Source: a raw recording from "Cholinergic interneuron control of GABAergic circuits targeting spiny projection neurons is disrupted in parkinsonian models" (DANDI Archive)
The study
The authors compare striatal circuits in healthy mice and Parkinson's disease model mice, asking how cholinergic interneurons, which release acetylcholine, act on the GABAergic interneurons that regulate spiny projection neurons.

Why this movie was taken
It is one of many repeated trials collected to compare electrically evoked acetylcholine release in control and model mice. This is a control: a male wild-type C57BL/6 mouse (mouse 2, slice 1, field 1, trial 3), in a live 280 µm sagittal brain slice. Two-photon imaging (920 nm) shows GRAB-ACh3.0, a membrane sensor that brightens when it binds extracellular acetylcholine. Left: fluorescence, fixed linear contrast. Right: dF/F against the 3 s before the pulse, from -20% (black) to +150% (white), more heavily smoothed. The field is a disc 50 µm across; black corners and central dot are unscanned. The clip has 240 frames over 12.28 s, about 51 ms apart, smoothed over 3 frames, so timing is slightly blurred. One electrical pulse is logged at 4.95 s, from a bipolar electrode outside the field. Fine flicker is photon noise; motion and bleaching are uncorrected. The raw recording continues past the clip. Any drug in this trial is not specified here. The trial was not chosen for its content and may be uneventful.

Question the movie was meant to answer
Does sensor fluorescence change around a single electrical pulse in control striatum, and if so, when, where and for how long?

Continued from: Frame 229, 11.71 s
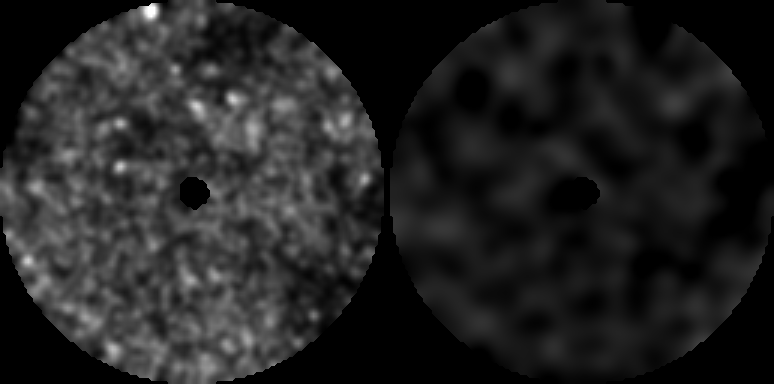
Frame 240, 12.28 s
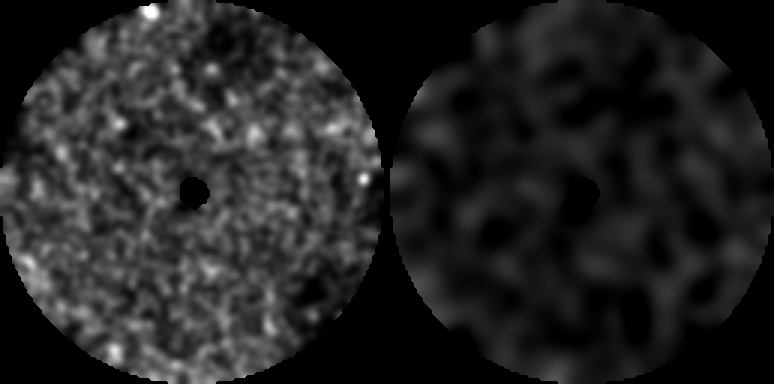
The striatal tissue ends the clip 7.3 s after the pulse with no resolved late acetylcholine release, its sensor signal about 5 to 6% below the reference after the slow loss across the trial. A weak dF/F rise near the dark, probably somatic area at the field's edge lasts from about 11.82 to 12.07 s, longer than most earlier patches, but it shifts position and is gone by 12.18 s. Sparse sensor makes dF/F noisy there, so noise remains likelier, although a small local release cannot be excluded. The coarser mottling at 12.28 s has dips as well as rises, probably because fewer frames are averaged at the clip's end.

The cholinergic axons' one resolved response therefore began within about a frame of the pulse, peaked near 35% within roughly 0.1 s, halved about 0.15 s later and faded by about 0.6 s. Brief synchronized release followed by cholinesterase clearance explains this best, with sensor unbinding probably stretching the decay. Recovery of the signal does not show that the terminals or downstream GABAergic interneurons had recovered.

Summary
Striatal cholinergic axons form a dense arbor that releases acetylcholine, which cholinesterase rapidly removes; here GRAB-ACh3.0 in the surrounding membranes reports what lies outside cells. From 0 to 4.88 s the tissue shows no resolvable transient, only a slow field-wide loss of signal, about 8% over the first 2.5 s, that is probably bleaching; scattered spontaneous release could be hidden in noise or the baseline. After the 4.95 s pulse, sensor signal rises across most of the neuropil, with the onset blurred into the 4.93 s frame. It averages 31% at 4.98 s, peaks near 35% at 5.04 s, declines from 5.09 s, is down to about a quarter at 5.29 s and, after a shallow tail, is back near its pre-pulse level by about 5.55 to 5.6 s. Many axons probably fired together, briefly outpacing clearance, with sensor unbinding trailing the transmitter. From then until 12.28 s no second release or field-wide rebound is resolved while the signal drifts to about 6% below reference. Dark, probably somatic areas rise least. Downstream GABAergic interneurons and spiny projection neurons were not measured.

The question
Yes: sensor fluorescence rises once, field-wide, around the pulse. At 5.04 s dF/F averages about 35%, with most of the field between about 10 and 60%. The rise begins within about a frame of 4.95 s, peaks within roughly 0.1 s, falls with a time constant near 0.2 s and lasts about 0.6 s. The movie answers when and how long clearly, but where only partly: the rise covers the disc and is uneven beyond pre-pulse noise, yet one trial cannot assign release sites. Smoothing and scan order blur the onset. The tissue did not measurably drift sideways, and nothing suggests that focus shaped the decay. One trial without a drug test cannot show reliability or mechanism.

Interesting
1. The peak here is about half that in control fields from two other mice (73 to 80%), yet larger than in another slice of the same mouse (15%), while onset and peak times agree. The number of axons recruited by the electrode, or sensor level, may set the size while release and clearance set the timing; confidence is moderate. Varying stimulus strength in one field would test it.

2. The rise is nearly simultaneous across 50 µm, with no travelling front; the slight lead of tissue near the centre recurs in other control fields and probably comes from scan order. A patch around bright membrane near one edge stays raised longer than the rest, to about 5.4 s. This suggests many distributed release points with some local unevenness; I am moderately sure of the breadth, less of the hot spot. Trial averaging and labelled cholinergic axons could test whether patches recur at varicosities.

3. The signal is about 8% higher at 0.00 s than in the reference window and falls steadily before any pulse. Four other control trials do the same to varying degrees, so bleaching or a light-onset effect on the sensor is likelier than falling acetylcholine tone; confidence in a biological cause is low. Unstimulated recordings with a muscarinic antagonist that blocks the sensor, or a binding-dead sensor, would separate these.

